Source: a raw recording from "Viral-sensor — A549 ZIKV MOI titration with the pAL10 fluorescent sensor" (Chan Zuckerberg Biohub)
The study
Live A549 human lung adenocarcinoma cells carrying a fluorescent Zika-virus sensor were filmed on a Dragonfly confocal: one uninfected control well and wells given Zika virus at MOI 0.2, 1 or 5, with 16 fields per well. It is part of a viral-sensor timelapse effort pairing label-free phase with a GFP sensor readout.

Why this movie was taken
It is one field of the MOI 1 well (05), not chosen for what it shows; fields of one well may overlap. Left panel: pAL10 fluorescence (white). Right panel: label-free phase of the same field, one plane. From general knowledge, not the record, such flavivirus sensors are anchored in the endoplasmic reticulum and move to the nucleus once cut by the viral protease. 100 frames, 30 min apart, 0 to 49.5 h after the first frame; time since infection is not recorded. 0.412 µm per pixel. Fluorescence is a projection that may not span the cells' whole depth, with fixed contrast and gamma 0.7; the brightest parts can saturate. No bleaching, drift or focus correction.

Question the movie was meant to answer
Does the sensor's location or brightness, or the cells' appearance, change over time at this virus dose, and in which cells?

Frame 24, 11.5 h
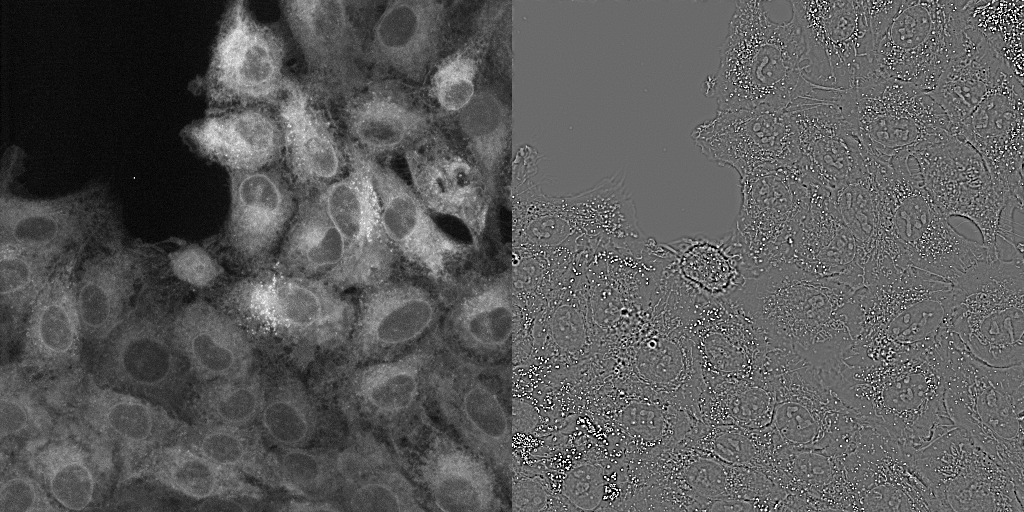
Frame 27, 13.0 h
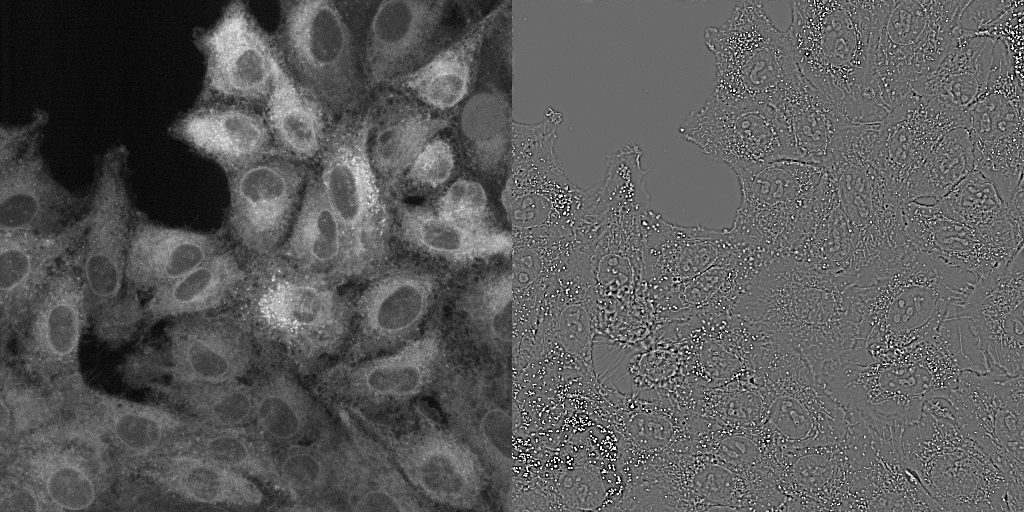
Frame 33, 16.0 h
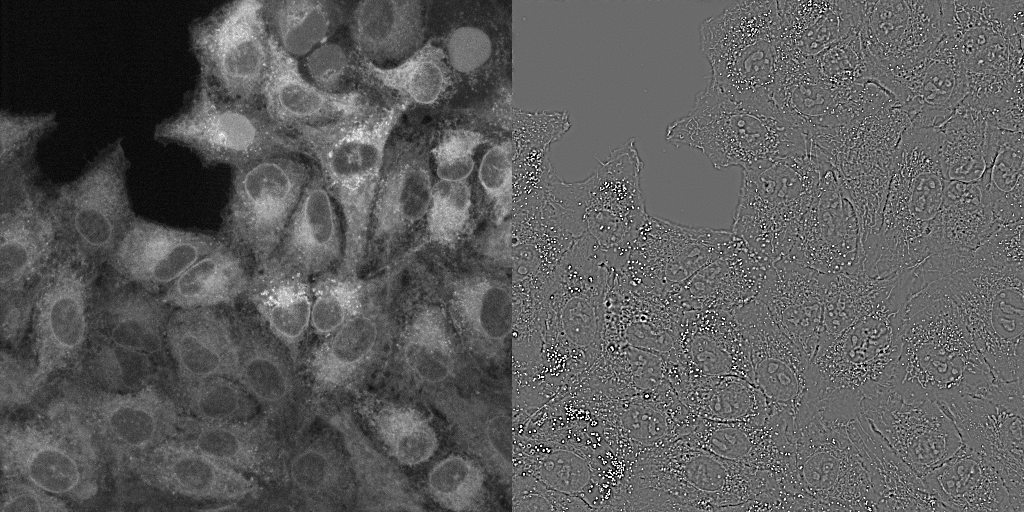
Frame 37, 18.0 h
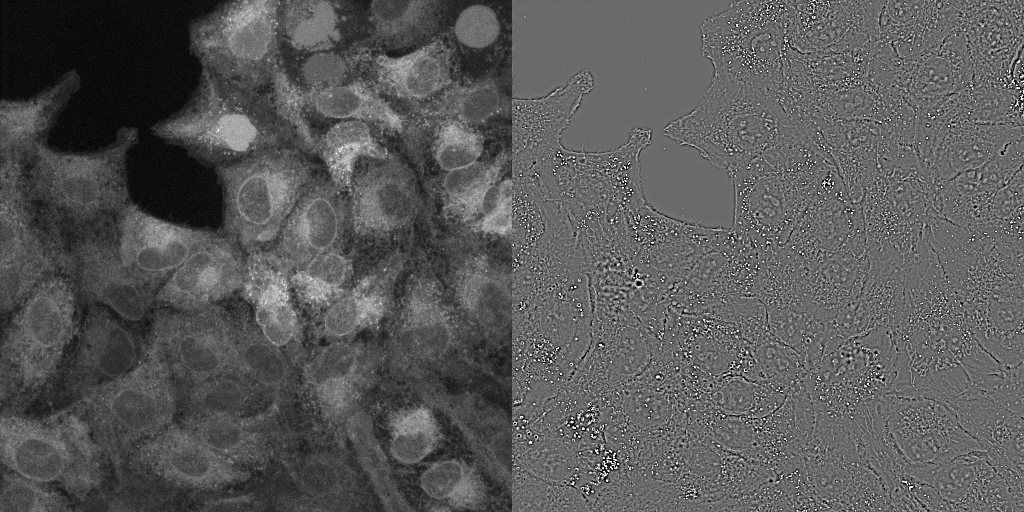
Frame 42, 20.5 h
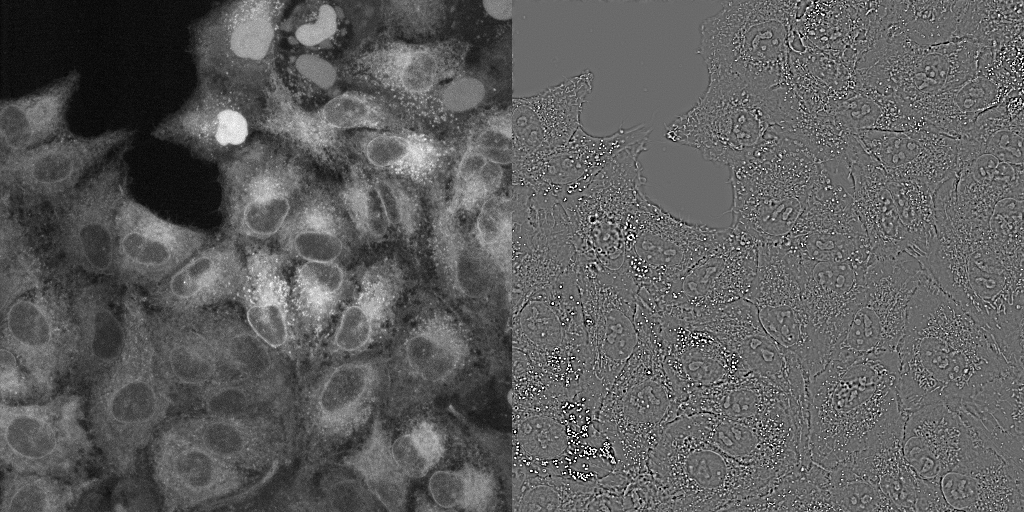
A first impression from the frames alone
Onsets fall into two waves separated by about 11 h without a new resident responder. In the notes, resident nuclei begin to fill at about 10.5-19 h (right margin, gap edge, topmost pair, upper gap edge, oval nucleus). No new resident onset is then recorded until 30.5 h at the left margin, followed by 34.5 h (a pair), about 36 h and 43.5 h. The quiet interval covers a period when many unfilled cells are present and dividing. A second round of infection by progeny from first-wave cells would produce such a gap. The 34.5 h pair arises near the oval-nucleus responder, which is compatible with local spread. The counts are small, lineage-related onsets are not independent, and cells at the borders escape tracking, so chance is a serious alternative.

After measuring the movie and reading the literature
Zika sensor onsets: a burst, lull, then more
In four filmed areas of one Zika-infected well, 27 of 45 counted nuclei filled with the infection sensor before 20 hours, only 2 between 20 and 30 hours and 16 later; whether the later ones came from newly made virus was not tested.

A cell carrying this sensor is thought to report infection when fluorescence leaves the cytoplasm and fills the nucleus. The claim was that cells in this field switch on in two batches with a silent interval between, because virus made by the first batch infects the second.

Two things must come first. The deciding test, blocking spread after entry, is not in the dataset. The one spatial test that could be run did not support spread: 16 late responders were no nearer to filled nuclei than random positions in the cell layer (mean rank 0.45, p=0.23). Virus mixing in the medium and moving cells could explain that.

The silent interval itself is there. In the main movie 0 of 12 counted onsets fall between 18.5 and 32 h: six come before and six after. Unfilled, dividing cells are plentiful meanwhile. A nucleus appearing at the right border at about 23.5 h enters already filled. Alone, such a gap arises by chance in 10-21% of random sequences.

Across four fields of the same MOI 1 well, 27 of 45 onsets come by 20 h, 2 between 20 and 30 h and 16 later. One mode is weakly rejected (Silverman p=0.03-0.04). Against a steady late rate the pooled evidence is p about 0.01-0.03, but this includes the movie in which the idea arose and, at the lower value, drops an ambiguous onset. The other three movies alone give 2 of 12, p about 0.17. Two of those three repeat the pattern, each with one onset inside the lull; 001000 has no late wave. Six of the 16 late onsets lie at a border, where arrivals are hard to exclude. The MOI 5 movie has a large early burst and only four later onsets, no clear second wave. One uninfected movie has no lasting filled nuclei.

A second round of infection remains the likeliest account, at about 50%: roughly 20 h between groups is plausible for one cycle plus sensor delay. Chance, and slow-responding cells infected by the original inoculum, are not excluded. Two pairs that filled after a division at the same site fit a role for cell state but do not show it. The projection may miss part of the cells' depth, and only 4 of 16 MOI 1 fields were seen.

The record has no paper. A dengue sensor of the same principle was filmed for only 20 h (PMC9640912); two-round live imaging exists for rotavirus (PMC11854656). Successive rounds of infection are expected biology; what is added is a set of onset times from four fields of one well.

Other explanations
1) Chance lull in a first burst with a random late tail (about 28%). FOR: main movie alone p=0.10-0.21; other movies alone p about 0.17; onsets at about 27.5 and 28 h; linked sisters; one well; unblinded curation. AGAINST: Silverman p=0.03-0.04 and pooled p about 0.01-0.03 against a constant tail, both including the discovery movie.
2) One inoculum with slow and fast cells, or residual virus entering late (about 17%). FOR: no spatial clustering; two pairs fill after a division at the same place (f30-31, and probably f63-64). AGAINST: a simple spread of delays would fill the lull. Untested without blocking spread.
3) Imaging or tracking artefact (about 5%). FOR: 6 of 16 late onsets lie within 22 px of a border; immigrants and nuclei re-forming after mitosis occur in the lull. Those I recognised were excluded (f48 in main; f47, f56-60 in 003003; f43-54 in 001002; f50 in 001000). The projection may not span the cells' depth, so a nucleus moving into it could look like a late onset or a dim one be missed. Gamma, fixed contrast and saturation change the apparent onset by frames, not by 10 h. Only 4 of 16 MOI 1 fields were seen, so excerpting could make the lull look deeper.
4) Filling unrelated to virus: unlikely but not excluded; 001000 has dim filled nuclei from the start, which were excluded.

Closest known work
Nearest for the sensor: PMC9640912 (opened), an ER-anchored, protease-released nuclear reporter in dengue-infected U2OS cells. Same: sensor principle, per-cell onset timing (from about 8 h, half-maximum about 14 h). Different: dengue at MOI 10, synchronised, 20-h movie, so no late onsets could be seen.
Nearest for two rounds: PMC11854656 (opened), live rotavirus spread in MA104 cells, primary detection about 8 h, second round in adjacent cells 2-4 h after death of the first. Different: tight local colonies and a trypsin test of release; here no clustering and no test.
PMC10144977 (abstract only): refers to multiple rounds of Zika replication; no single-cell onsets in the abstract.
Left as new: only the Zika-sensor onset times in four fields of one well. I found no paper plotting these, but the search was limited.

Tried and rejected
Fully automatic onset counts: contaminated by track breaks, mitotic re-formation and immigrants; they show only a shallow dip.
Main-movie-only statistics: not significant. Excluding the main movie: not significant (hand arithmetic from a check counts).
Local spread: no clustering. The first reader's example pair, at (474,134), lay 30 µm from a filled nucleus against a random median of 65 µm (rank 0.23); suggestive only.
Field overlap: first-frame strip matches of 0.79-0.92 between main and 003003 had unrelated offsets and did not persist.
Not done: blinded curation, the other 12 MOI 1 fields, MOI 0.2, the two other controls.

